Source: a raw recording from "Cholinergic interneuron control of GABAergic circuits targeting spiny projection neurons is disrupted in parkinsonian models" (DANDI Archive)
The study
Cholinergic interneurons release acetylcholine in the striatum, where it acts on GABAergic interneurons that regulate spiny projection neurons. The authors compare this circuit in control mice and Parkinson's-model mice.

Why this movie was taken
It is one of many repeated trials, collected to measure electrically evoked acetylcholine release in both groups. This is a model mouse (male C57BL/6, keyword "dopamine depletion"; mouse 2, slice 4, field 2, trial 1). A live 280 µm sagittal slice expresses GRAB-ACh3.0, a membrane sensor that brightens when it binds extracellular acetylcholine, imaged by two-photon at 920 nm. Left: fluorescence, fixed contrast. Right: dF/F against the 3 s before the pulse, from -20% (black) to +150% (white). The scanned disc is 50 µm across; corners and central dot are unscanned. Frames are about 51 ms apart, 0 to 10.33 s. One electrical pulse is logged at 4.95 s, from a bipolar electrode outside the field. Frames are smoothed over time (1-2-1, three frames) and space, so onset timing and fine detail are blurred; fine flicker is photon noise. Motion and bleaching are uncorrected. Any drug treatment is not given here. The recording was not chosen for its content and may be uneventful.

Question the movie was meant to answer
Does sensor fluorescence change around a single pulse in this field, and if so when, where, how much and for how long?

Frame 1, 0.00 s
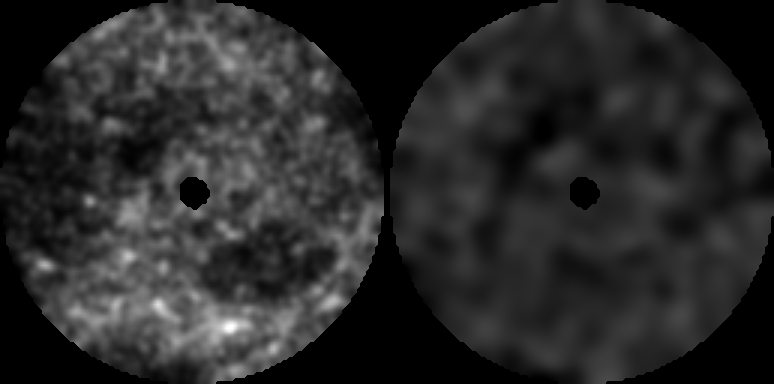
The tissue is striatal neuropil, a mesh of axons, dendrites and glial processes in which sparse cholinergic interneurons spread very dense axonal arbors. In slices these neurons typically fire on their own at a few hertz. Their varicosities release acetylcholine that acts on nicotinic and muscarinic receptors, including those on GABAergic interneurons, until acetylcholinesterase breaks it down. Dopamine normally restrains cholinergic interneurons through D2 receptors, so dopamine loss in this model could alter release; in other slices a 6-OHDA lesion slowed their spontaneous firing from about 2.6 to 1.7 Hz [PMC7380940]. The coming pulse should excite local axons together and test how much acetylcholine they release and how quickly it is cleared.

GRAB-ACh3.0, built on a muscarinic M3 receptor scaffold, sits in the plasma membrane, and its fine mottled signal fits many thin, sensor-bearing processes packed together. A dim oval of roughly 16 by 9 µm is probably a cell body whose interior lacks membrane sensor; a vessel or fibre bundle could also exclude it. The broader dim areas may be similar, or places of weak expression.

Nearly five seconds before stimulation, the field is at rest: dF/F lies about 6% above the later reference window, as an unbleached sensor would, with faint patches that photon noise can explain. Resting fluorescence mixes expression level with any tonic acetylcholine, so it cannot reveal absolute transmitter concentration.

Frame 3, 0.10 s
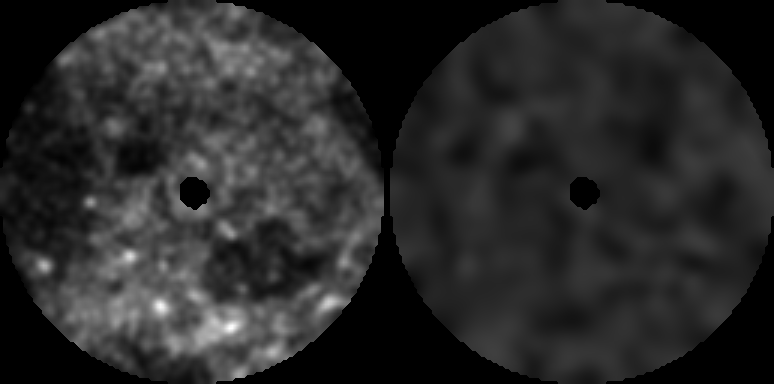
The neuropil stays at rest, with no acetylcholine transient over this tenth of a second. The sensor's dF/F holds at about 6% above the later reference, unchanged since the first frame, and its faint patches shift or fade between neighbouring frames. The slightly flatter map now probably reflects less photon noise, not a fall in transmitter.

This quiet does not mean that the cholinergic axons are silent. At a few hertz, a given interneuron could easily fire no spike in 100 ms, and small releases from scattered varicosities could be lost in the noise, particularly if acetylcholinesterase clears them quickly.

The anatomy holds still: the oval sensor-poor profile keeps its place, as does a smaller gap of about 5 to 6 µm near the field centre, perhaps a grazed soma, a thick dendrite or a capillary. Several bright puncta also persist, so they are probably lasting structures, such as sensor-rich membrane, internalised sensor or autofluorescent granules, rather than momentary release sites.

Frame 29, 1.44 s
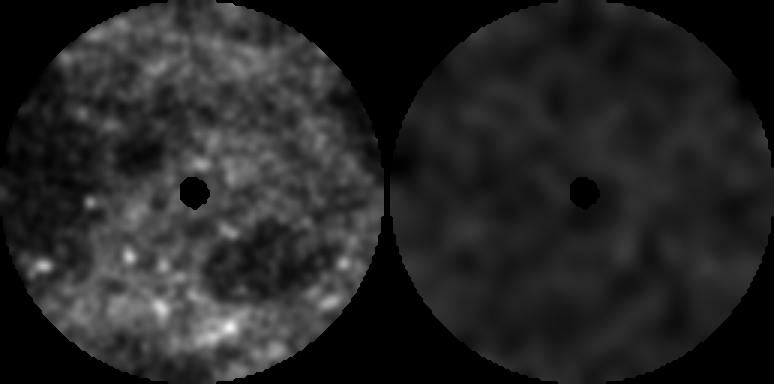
The striatal neuropil remains at rest, with no field-wide or lasting local acetylcholine rise over another 1.3 s. GRAB-ACh3.0 dF/F stays near zero, and its weak patches appear in different places from one moment to the next, as photon noise would. If anything, the sensor signal settles by a few percent, which bleaching could explain without any fall in transmitter.

This longer quiet says more than the first 100 ms did. An interneuron firing at a few hertz would probably have spiked several times by now, so any spontaneous release here is probably too small, too scattered or too poorly synchronised across axons to stand above the noise. Alternatively, the local cholinergic neurons may be firing little; the sensor alone cannot separate these possibilities.

The oval sensor-poor profile and the persistent puncta hold their positions, so the tissue is stable enough for a comparison with the evoked response.

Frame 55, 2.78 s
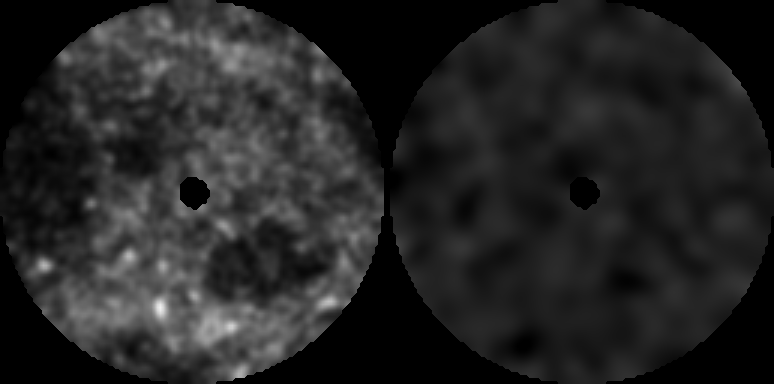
The striatal neuropil stays at rest, with no acetylcholine transient that is shared across the field or persists at one site. The strongest GRAB-ACh3.0 deviations, bright and dark alike, often fall in or near the sensor-poor oval, and none keeps its place from one moment to the next. Few photons come from there, so dF/F divides by a small baseline and exaggerates noise; these spots are poor candidates for release sites.

Since 1.95 s the recording has been inside the baseline window, so an average near zero is partly built in, and steady tonic acetylcholine would be hidden. A brief synchronous burst or a pause in release could still appear as a shared rise or dip, and neither does. Cholinergic axons may therefore be releasing sparsely and out of step, or hardly at all. The settling noted earlier continues more slowly, at roughly 1% per second, most simply as bleaching; a slow fall in tonic acetylcholine would look the same. It is far too gradual to be mistaken for an evoked response.

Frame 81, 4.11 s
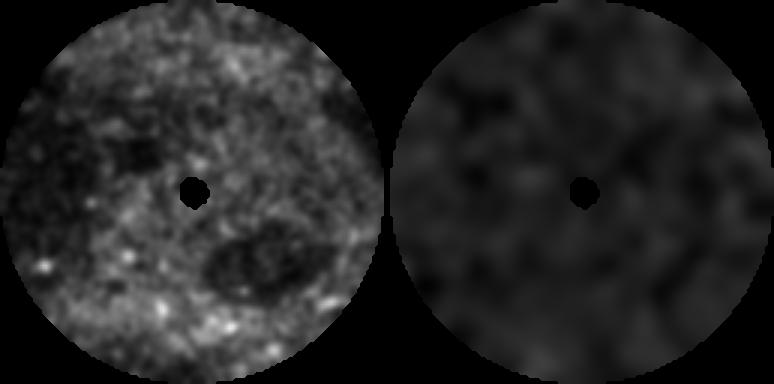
The striatal neuropil is still at rest 0.84 s before the pulse, with no acetylcholine transient that spreads across the field or stays at one site. GRAB-ACh3.0 dF/F hovers near zero. The most structured deviation, at 3.44 s, is a small brighter patch with a dark arc beside it at the smaller sensor-poor gap, and it is gone by 3.65 s. Acetylcholine release should brighten the sensor without darkening its neighbours, and the tissue around the gap does not measurably move then, so this pairing is more likely noise over a weak baseline than release from a varicosity.

The cholinergic axons therefore show no detectable synchronised release before stimulation, although sparse, asynchronous release and steady tonic acetylcholine remain possible. The soma-like oval and the bright puncta persist in place, so a shared rise after the pulse would be hard to attribute to drift.

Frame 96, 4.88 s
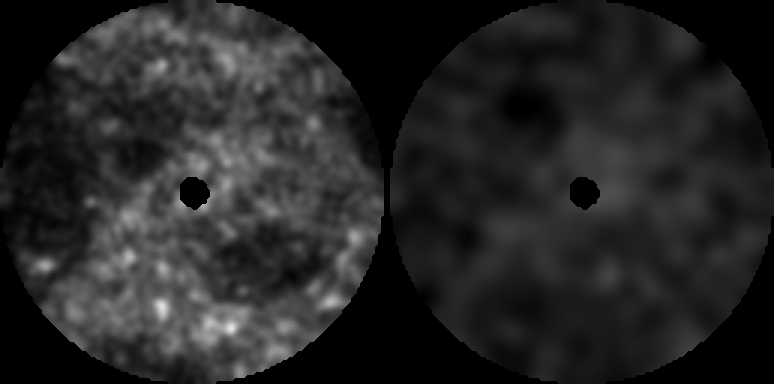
The cholinergic axons show no clear synchronised release up to about 4.83 s, when GRAB-ACh3.0 dF/F is still within a few percent of zero. At 4.88 s the sensor brightens modestly, by perhaps 10 to 20%, in neuropil around the centre of the field, more broadly than the earlier noise patches, while the rim stays near baseline.

This precedes the logged pulse by 0.07 s, but the three-frame smoothing borrows from the next frame, which may straddle the pulse. It is therefore probably the leading edge of evoked acetylcholine release rather than spontaneous release. If each scan reaches the centre last, the centre of the straddling frame would be sampled after the pulse and its rim before it, so this pattern does not locate the release.

A patch near the smaller sensor-poor gap is dark here too, but it was already dark one frame earlier, so it is not part of the response and is probably noise over a weak baseline. The soma-like oval looks a little less distinct, within its usual frame-to-frame variation, and the tissue has not shifted. A true response should spread and persist after the pulse.

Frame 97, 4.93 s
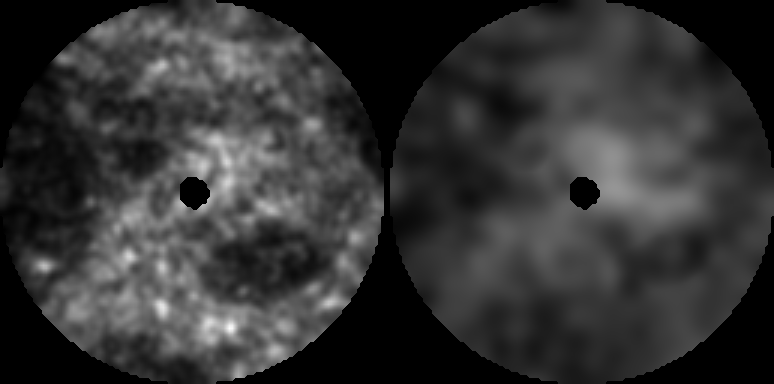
Cholinergic axons are now probably releasing acetylcholine together: GRAB-ACh3.0 brightens across much of the neuropil, to roughly 60 to 80% dF/F in the strongest area near the field centre and about 15 to 20% elsewhere. Growth from the same region that brightened at 4.88 s supports evoked release over noise. A single pulse can fire many axons at once, and calcium entering their varicosities would trigger vesicle fusion, something the unsynchronised resting axons did not visibly achieve.

The strongest rise curves through neuropil beside the centre and along the soma-like oval, while the oval's interior rises less. That fits acetylcholine binding outward-facing membrane sensor, with little sensor inside the profile.

Sensor-poor tissue on one flank stays near baseline. Scan order and temporal smoothing could still exaggerate the central lead, so it cannot yet be called a release hotspot or a spreading wave.

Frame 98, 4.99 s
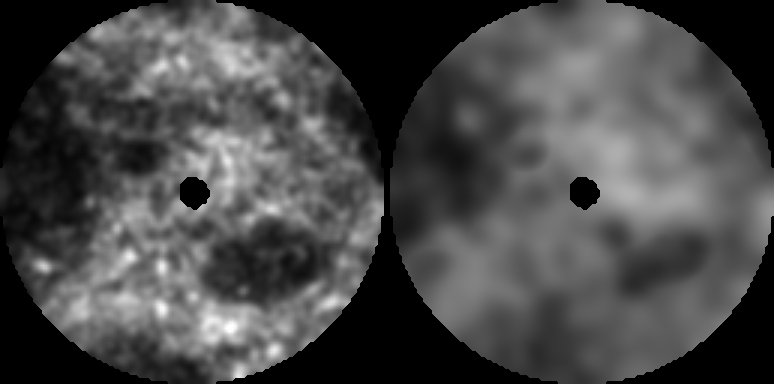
Acetylcholine has now risen across nearly the whole neuropil within about 50 ms of the previous frame, so the pulse has probably fired many cholinergic axons together. GRAB-ACh3.0 dF/F averages roughly 40 to 50% in the outer neuropil, up from about 15%, while the brightest central region gains less, to about 90 to 100%. Acetylcholine diffusing from the centre would probably need a few tenths of a second or more to cover 25 µm, so release from varicosities throughout the field fits better than a spreading wave. The outer catch-up also suggests that scan order and smoothing exaggerated the central lead, although the centre remains strongest.

The soma-like oval and the smaller gap now stand out as low-response islands, as expected where there is little sensor membrane. The dim flank also lags. I called it sensor-poor tissue; it could be a fibre bundle with few release sites, but weak sensor expression over background fluorescence would look similar, and the dF/F map itself damps dim tissue.

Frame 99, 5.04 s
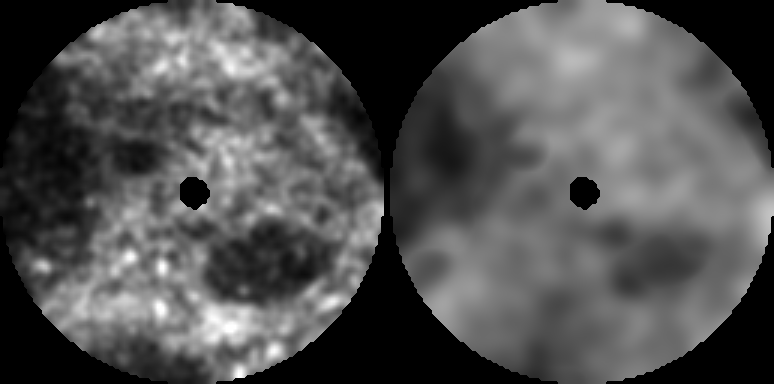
Acetylcholine binding is at or close to its peak, and the response is evening out across the neuropil. GRAB-ACh3.0 dF/F climbs to roughly 70 to 80% in the upper outer neuropil, while the strongest area beside the centre slips from about 90 to 80% and no longer stands out. Neuropil beyond the soma-like oval stays lower, near 55 to 65%. From inner to outer neuropil the average rise is now nearly equal, about 60 to 65%, which argues against a central release hotspot. The centre simply runs about 50 ms ahead, as it would if each scan reached the centre last and so caught it later after the pulse.

The slowing rise fits a single brief volley: vesicle fusion was probably over within milliseconds, and the sensor is still completing its response. Acetylcholinesterase is probably already removing free transmitter, although sensor unbinding can let the signal outlast the acetylcholine itself. The small central drop may be the first sign of that decline.

The soma-like oval does respond, to about a third above baseline, roughly half the neuropil's rise; sensor on its membrane or blurred light from neighbouring neuropil could supply it. The core of the dim flank rises about 15% on a map that damps dim tissue, and nearer 25 to 30% without damping. The smaller gap is too noisy to call unresponsive. Sparse release in the flank remains possible.

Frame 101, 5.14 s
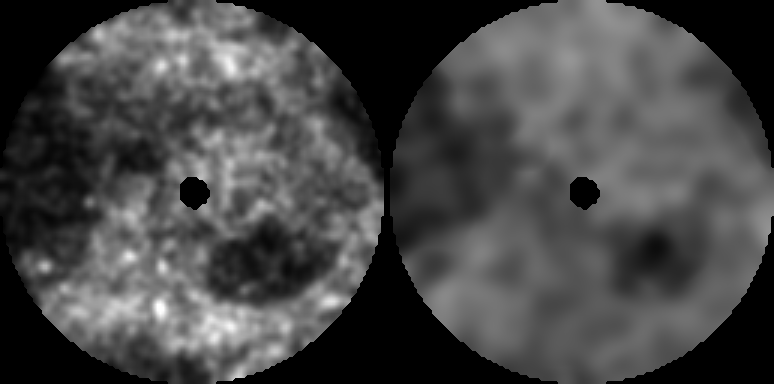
Acetylcholine clearance now outpaces new binding, so the sensor response has passed its peak. GRAB-ACh3.0 dF/F falls in two successive steps through the better-responding neuropil, from roughly 60 to 70% at 5.04 s to about 45 to 55%, and the raw fluorescence dims with it. The centre began to fall about one frame before the rim, just as it rose first, so its whole time course runs ahead; that fits the scan reaching it later, not faster clearance there.

Apart from this offset the fall is shared across the field, with no bright region spreading outward, which fits removal close to many release sites. Acetylcholinesterase is probably the main agent, with diffusion diluting what remains. The sensor is losing about a quarter of its signal in 100 ms, so its unbinding does not hold the response up for long, although it may still lag behind free transmitter.

The dim flank loses only a few percent, in keeping with its small response. The darkening spot inside the soma-like oval probably reflects noise over a weak baseline.

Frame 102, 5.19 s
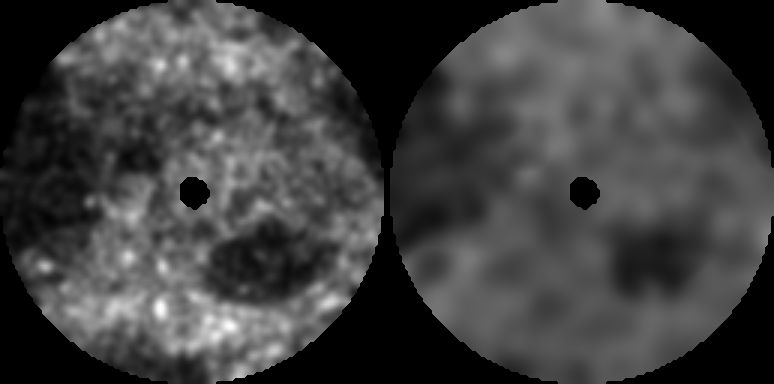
Acetylcholine removal continues, and GRAB-ACh3.0 in the better-responding neuropil falls again, from roughly 45 to 55% dF/F to about 37 to 45%, with the upper outer neuropil still slightly higher. A little over a third of the signal seen at 5.04 s has gone in 150 ms, without a plateau or second rise. That argues against substantial continuing release after the pulse, although weak asynchronous release could be hidden within the decline.

If the sensor is heading back to zero, this pace suggests a decay constant a little over a quarter of a second. Free acetylcholine probably disappears faster, because acetylcholinesterase acts within milliseconds in other work, so sensor unbinding may contribute. It cannot be the whole pace: the same sensor decays about twice as fast in a control field of this study, and inhibiting acetylcholinesterase prolongs its signal in other striatal slices [PMC13449880]. One trial cannot separate the two, or show whether dopamine loss has altered clearance.

The decline remains shared on both sides of the soma-like oval. The oval's dark spot has broadened and become less deep, supporting noise over a weak baseline.

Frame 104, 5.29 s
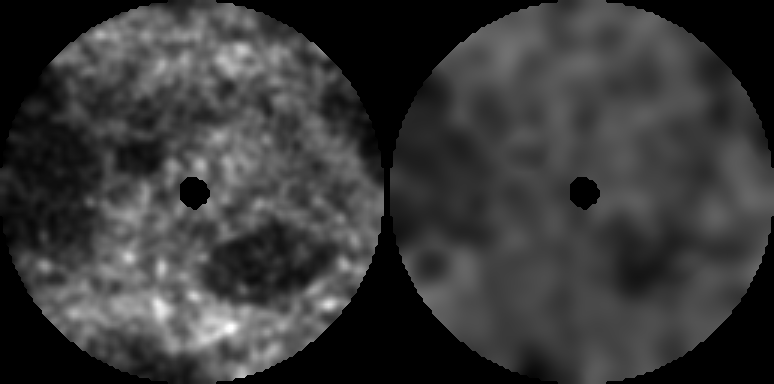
Acetylcholine binding keeps receding through the neuropil: GRAB-ACh3.0 in the better-responding areas slips from roughly 37 to 45% dF/F to about 27 to 33% in 100 ms. That loss of about 30% matches the preceding pace, so the decline still fits a single decay constant of a little over a quarter of a second. Acetylcholinesterase has probably removed most free transmitter by now, so the pace may reflect the last clearance and sensor unbinding together. Any late release is too weak to slow the decline visibly.

The dim flank and soma-like oval change little while responsive neuropil falls toward them, so the response map flattens even though the oval remains clear in raw fluorescence. This is expected where little sensor responded.

A small low-response spot near the flank overlaps a bright punctum, which has itself faded by 5.29 s. Autofluorescence or internalised sensor could explain the weak response, but smoothing links these frames, so noise remains possible.

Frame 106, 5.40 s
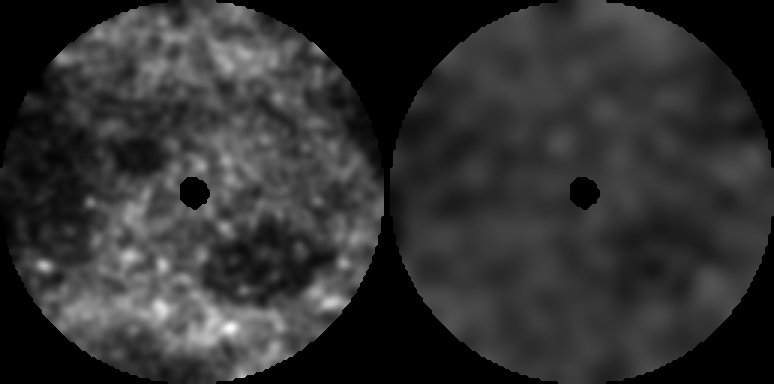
The acetylcholine signal keeps falling across the neuropil, and GRAB-ACh3.0 in the better-responding areas drops from roughly 27 to 33% dF/F to about 17 to 22%. Only about a quarter of the 5.04 s response remains. Losing over a third in 100 ms still fits a decay constant near a quarter of a second, so there is no sign yet of a slow tail from lingering acetylcholine or prolonged release. Acetylcholinesterase has probably removed most free transmitter, but the movie cannot say whether the remaining clearance or sensor unbinding sets this pace.

Responsive neuropil has now fallen so far that the dim flank barely stands apart, while the soma-like oval remains only slightly lower. One rim patch opposite the flank briefly stays brighter at 5.34 s, then fades and changes shape, so noise explains it better than renewed release from a varicosity.

The low-response spot near the flank has largely gone as its punctum brightens again, favouring noise over the autofluorescence or internalised sensor I suggested.

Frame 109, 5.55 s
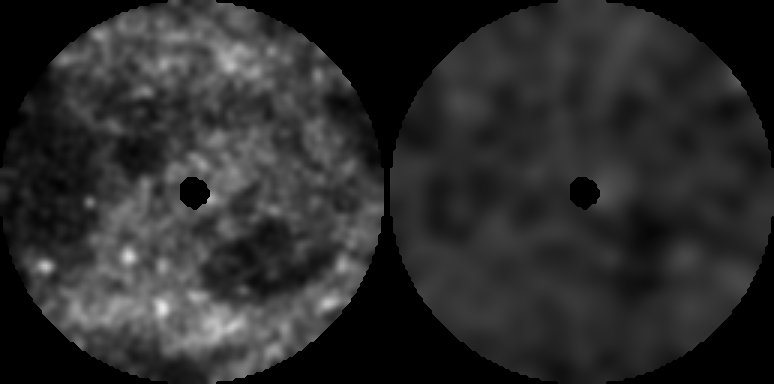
Acetylcholine keeps leaving the sensor, and the striatal neuropil is now approaching its resting state. GRAB-ACh3.0 dF/F in the responsive areas falls from roughly 17 to 22% to about 9 to 13% in 150 ms, leaving about a sixth of the 5.04 s response. Losing about 40% in that time still fits a decay constant a little over a quarter of a second, so there is no clear slow tail. Acetylcholinesterase is probably keeping free transmitter low while the last bound sensors let go, although steady weak release could be hidden this close to the noise.

The dim flank and responsive neuropil now differ by little more than flicker. The one exception is a patch about 3 µm across beside the field centre: it edges up from about 21 to 29% while its surroundings fade. That is larger than the excursions of similar patches before the pulse, so a brief extra release there is possible, but it lies at the edge of the unscanned dot, and a single case in smoothed frames cannot establish it. Paired bright and dark spots in and beside the soma-like oval look like noise over its weak baseline, since the oval itself has not moved.

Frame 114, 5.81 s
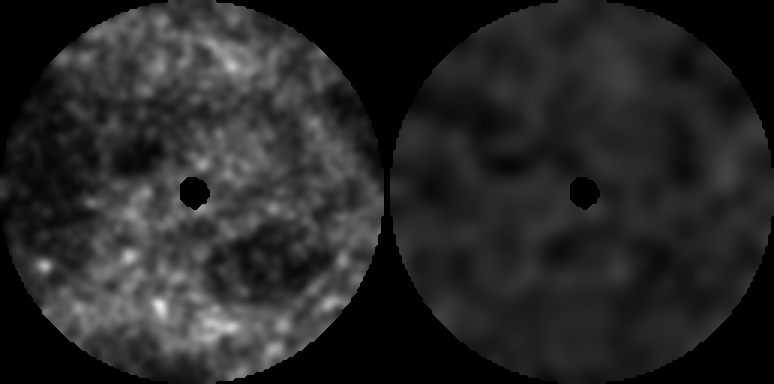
The neuropil has now nearly returned to rest, as the last acetylcholine-bound sensors let go. GRAB-ACh3.0 dF/F in the responsive areas eases from roughly 9 to 13% to about 3 to 7% in 260 ms, close to what the earlier decay constant predicts. The remaining difference from baseline is within a few percent, so a weak slow tail cannot be excluded, but no second rise appears across the field. Under these conditions, one volley therefore leaves the sensor elevated for at least 0.85 s, while free acetylcholine was probably gone much sooner.

The patch beside the field centre holds near 25 to 30% to 5.60 s and drops into its surroundings by about 5.70 s, so any extra release there lasted no more than about 0.2 s. Dark spots around the smaller sensor-poor gap and the nearby dim neuropil last a few smoothed frames and change shape; noise over a weak baseline explains them better than a local loss of acetylcholine. The soma-like oval and main puncta remain in place, so the fall is not simply loss of focus.

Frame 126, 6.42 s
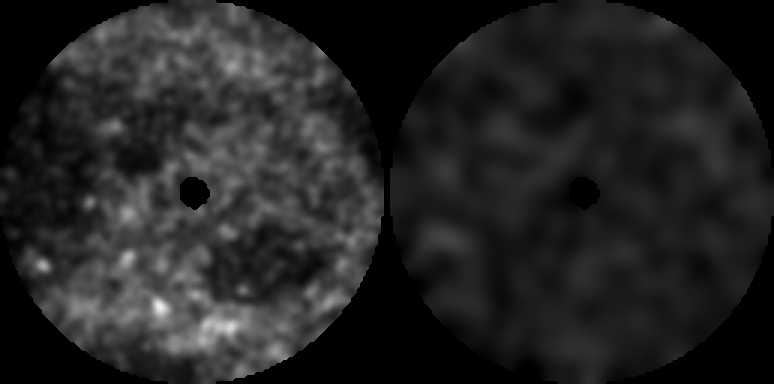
The neuropil has returned to rest: almost all sensors have released their acetylcholine, and no second release follows. GRAB-ACh3.0 dF/F in the areas that responded eases from about 3 to 7% to within a few percent of zero by about 6.1 s, then stays flat. This fits the quarter-second decay running to completion, without a detectable slow tail.

The flat stretch also shows no clear dip below baseline. In other work, cholinergic interneurons can pause after synchronous activation, and muscarinic autoreceptors can curb their release. Either may be happening here, but if tonic acetylcholine is low, or the sensor barely registers it, a pause would leave little trace. Bleaching could also mimic a dip of a few percent.

The bright punctum on the dim flank fades around 6.12 s and returns. At 6.42 s a brighter arc borders a darker spot there, so noise or slight tissue movement explains it better than renewed release.

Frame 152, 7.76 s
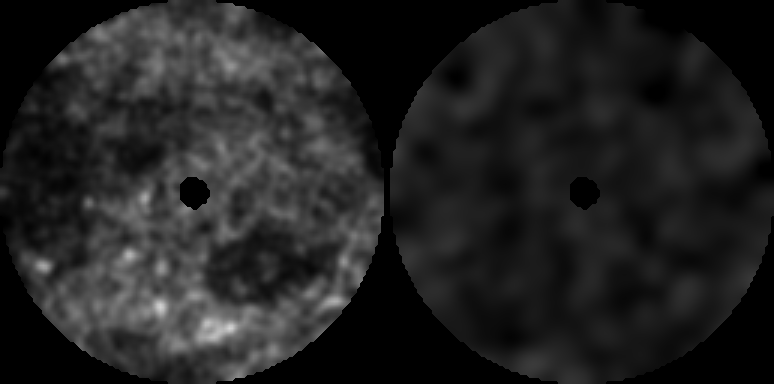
The striatal neuropil stays at rest through 2.8 s after the pulse, so the cholinergic axons produce no detectable second round of synchronised release. GRAB-ACh3.0 dF/F remains within a few percent of zero, and its weak bright and dark patches change place without growing or spreading. In other work, cholinergic interneurons can fire a rebound after a pause; no shared rise of that kind appears here, although a few unsynchronised spikes would probably be hidden.

If anything, the sensor signal settles slightly lower than at 6.42 s, perhaps by a few percent. Bleaching is the simplest explanation, and a small fall in tonic acetylcholine cannot be separated from it. The arc beside the dim flank's punctum fades by about 6.9 s, which supports noise or slight movement over renewed release. The soma-like oval and main puncta keep their places, so the flat signal does not reflect lost tissue or focus.

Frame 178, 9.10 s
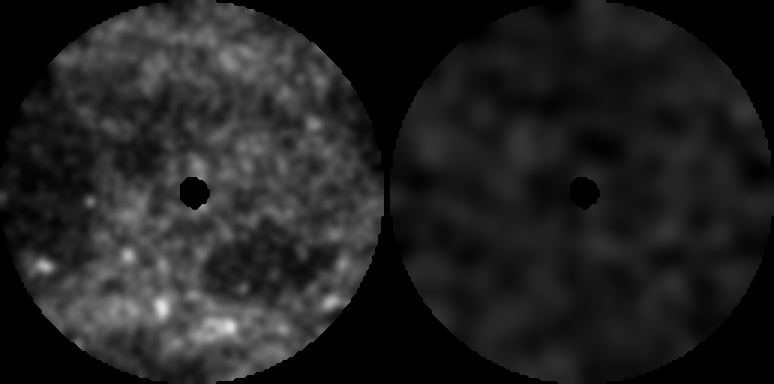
The striatal neuropil remains at rest to 4.15 s after the pulse, with no acetylcholine rise shared across the field or held at one site. GRAB-ACh3.0 dF/F stays within a few percent of zero, and its faint patches rearrange between samples about 0.2 s apart, much as they did before stimulation. The settling seen at 7.76 s continues very slowly, by under 1% per second, in line with the gentle decline before the pulse. Continued bleaching is the simplest reading, and a small fall in tonic acetylcholine cannot be told from it.

The volley therefore left no visible lasting change in sensor-reported acetylcholine. The cholinergic interneurons may well have resumed their own firing, but unsynchronised release would be as hard to detect now as it was before the pulse. Only another stimulus could show whether their terminals have recovered their capacity to release.

The smaller sensor-poor gap looks sharper at 7.97 and 8.89 s than at 8.43 or 9.10 s, probably from noise, while the soma-like oval and main puncta stay in place.

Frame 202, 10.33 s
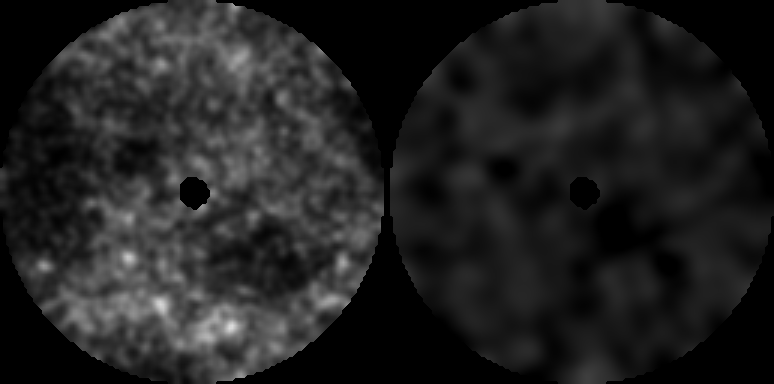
The striatal neuropil stays at rest to the end of the recording, 5.4 s after the pulse, with no further synchronised acetylcholine release. GRAB-ACh3.0 dF/F remains within a few percent of zero, and its weak patches differ from one sample to the next. The darker patch bordering the soma-like oval at 10.33 s appears only in the final, grainier frame, which probably has less temporal averaging, so it is no evidence of a local fall in acetylcholine.

Across the trial, one pulse evoked a single, nearly field-wide rise of roughly 60 to 90% dF/F, peaking within about 0.1 s and fading within about a second. This shows that cholinergic axons in this model slice can still release acetylcholine when driven together, and that the signal then clears without a detectable tail. Whether dopamine loss changed the size or speed of that response requires repeated trials and control slices.

